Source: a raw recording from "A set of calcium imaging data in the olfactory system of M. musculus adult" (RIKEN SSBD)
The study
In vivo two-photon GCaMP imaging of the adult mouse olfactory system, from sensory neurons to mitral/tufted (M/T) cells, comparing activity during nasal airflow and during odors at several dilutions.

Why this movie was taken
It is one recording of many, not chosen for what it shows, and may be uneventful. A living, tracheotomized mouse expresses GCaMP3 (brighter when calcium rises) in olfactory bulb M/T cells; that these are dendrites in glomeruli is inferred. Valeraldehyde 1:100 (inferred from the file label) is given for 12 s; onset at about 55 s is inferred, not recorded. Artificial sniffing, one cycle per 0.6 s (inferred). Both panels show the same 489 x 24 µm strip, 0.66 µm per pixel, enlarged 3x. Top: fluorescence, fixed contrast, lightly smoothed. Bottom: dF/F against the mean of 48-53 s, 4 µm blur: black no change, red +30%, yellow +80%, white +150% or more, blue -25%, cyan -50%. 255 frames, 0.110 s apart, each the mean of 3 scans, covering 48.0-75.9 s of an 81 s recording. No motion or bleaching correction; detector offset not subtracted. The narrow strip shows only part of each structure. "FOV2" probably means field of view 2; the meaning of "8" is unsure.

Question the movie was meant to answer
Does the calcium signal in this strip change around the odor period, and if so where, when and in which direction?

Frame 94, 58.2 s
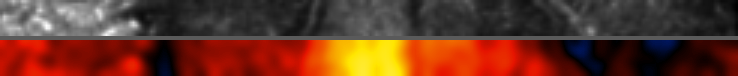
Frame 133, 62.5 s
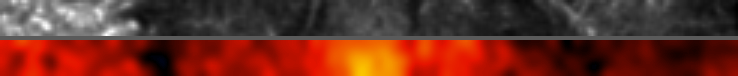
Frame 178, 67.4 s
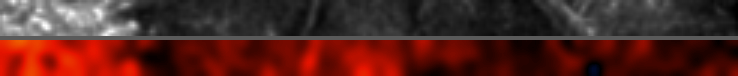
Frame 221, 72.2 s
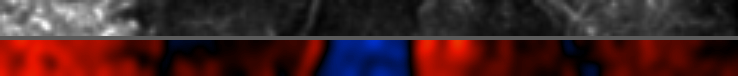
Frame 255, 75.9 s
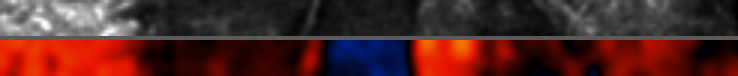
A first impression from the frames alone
Neighbouring glomeruli excited by the same odor are left in opposite states. Seen: both midstrip territories rise strongly from 55.2 s. From about 68.7 s to the end, the one nearer the tangle stays roughly 10% below baseline, while the adjoining half of its partner is elevated, with a sharp change of sign at the gap. My notes record the same split in three other valeraldehyde trials of this field. Established: sensory neurons of one receptor type converge on a glomerulus, so neighbours can receive different input histories. Inference: one receptor channel may lose its airflow drive after strong stimulation while the next regains or overshoots its own, so the odor leaves a spatial afterimage. Bleaching cannot produce the elevated side, and a broad blood or focus change should not reverse across a few micrometres. Local odor-evoked movement is not excluded.

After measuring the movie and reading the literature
One odor leaves neighbouring glomeruli in opposite states
After a 12-second strong odor ends, one patch of a mouse's smell centre drops, pauses and then rebounds into stronger sniff-by-sniff activity while the patch beside it sits slightly below its earlier level, in all four repeats from a single field of view.

The tests this claim most needs could not be run: no blank trial, lower dose, calcium-insensitive label, axial correction or sensory-terminal recording was available. One test came out partly against it: the patch that ends low, G1, was already declining before the odor in all four trials, and a straight-line extrapolation would reach or pass its final level in three of them.

What is seen is repeatable within one field. Valeraldehyde drives two adjoining patches of mitral/tufted tissue, G1 and G2, across a dark gap. After the odor G1 sits about 9-12% below its 48-53 s level on the colour scale and the near part of G2 about 29-37% above it, in 4 of 4 trials. G2 exceeds every pre-odor frame in all 66 late frames of every trial; G1 is below every pre-odor frame in 44 to 66 of 66. In the main movie the sign flips over about 8 um.

G2 is not simply left high. It falls to about baseline at odor offset and then climbs over 1-3 s (4/4). The split is also in the sniff-locked amplitude: after/before ratios are 2.7-5.1 in G2 and 0.54-0.67 in G1, against 1.2-1.5 in a reference area. G2's later lag can be explained by a later component added to in-phase background, so no phase change is claimed.

Could the processing have made it? The displayed dF/F depends on the 48-53 s baseline, which flatters G1's dip; against the last 2.4 s before odor G1 is still lower in 4/4. Black-level cutting inflates top-panel percentages but not amplitude ratios. Averaging three scans and the 4 um blur cannot create opposite signs across whole patches. Lateral drift of about 1 um is too small. Axial movement is unlikely for G2's rebound but remains possible for a small part of G1's dip.

The cause is untested. The first reader proposed lost airflow drive in one receptor channel and overshoot in the next. The opposite sniff amplitudes fit that, but valeraldehyde lingering in nose or tubing explains the raised side about as well, especially as its starting level climbs over trials 6 to 8. The pause before the rebound is not expected of washout alone; offset inhibition is an inference.

The nearest work I opened reports OFF and inhibited glomeruli; long odors are known to depress later responses. Left as new is two co-excited neighbours parting after odor with opposite sniff amplitude, in one field, probably one mouse, one odor and one dose. The probable source paper could not be opened.

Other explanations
(1) Lateral movement: about 1 um drift, simulated larger shifts give at most about 6%; 0.02.
(2) Axial movement: not testable without a second label or volume data. Tripled sniff amplitude in G2 and flat change inside G1 argue against; right-hand structure still matches at r about 0.98. 0.05 overall, higher for G1's small dip alone.
(3) Pre-odor decline (bleaching, airflow adaptation or carry-over) continuing into the low side: live for G1, about 0.35; extrapolation matches or exceeds the dip in 3/4 trials. It cannot raise G2.
(4) Global brightness or stronger sniffing after odor: the reference amplitude rises 1.2-1.5 fold and trial 6 has a general rise, so a contributor; as sole cause 0.03, because G1 moves the other way.
(5) Residual odor: about 0.5 for the raised side, the main rival to an afterimage.
(6) Lateral inhibition of G1 by neighbours: G1 is below baseline before G2 has climbed, so not needed for the initial fall; about 0.2 as a contributor, untested.

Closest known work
Nearest opened: PMC3578271 (excerpts): mouse juxtaglomerular neurons and glomerular neuropil in vivo; of 91 responding glomerular regions 87% ON, 11% inhibited, 2% OFF. Same: offset rises and below-baseline glomeruli exist. Differs: no report, in the passages read, of two co-excited neighbours parting after odor, or of changed sniff locking. What is left as new is only that combination, in one field.
PMC4219419 (excerpts): occasional mitral off-responses, none in almost 1000 external tufted cell-odor pairs. Single cells.
PMC4585128 (excerpts): after a 30 s odor, M/T glomerular odor responses are reduced for minutes, attributed to sensory neuron adaptation. Tests later odor pulses, not airflow-locked activity.
PMC3610170 (excerpts): offset signals in awake mice can come from sniff bursts; here the 0.6 s rhythm is constant.
PMC7378796 (excerpts): sniff-locked M/T calcium signals.
Also opened in excerpts, less relevant: PMC8127944, PMC9352350; PMC8275716 and PMC10957668 gave no matches.
Memory only, not opened: Patterson, Lagier & Carleton 2013 PNAS, odor 'afterimage' in M/T cells, probably the closest concept; a title search did not return it.

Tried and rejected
Lateral motion. Saturation and repeated frames. Noise at non-sniff frequencies. First registration script failed on a library argument. Withdrawn: 'left elevated' became 'pauses, then rebounds'; the G2 figure of +26% was clipped and is now about +30 to +37%; a sniff-phase shift of the same cells is not claimed, because adding a later component explains it. Not runnable: blank trials, lower dose, calcium-insensitive label, axial correction, the full 81 s. Displayed frames average 3 scans at 0.110 s, so a 26 ms lag is below one frame and rests on multi-cycle fits. Ten searches found no matching report in open papers.

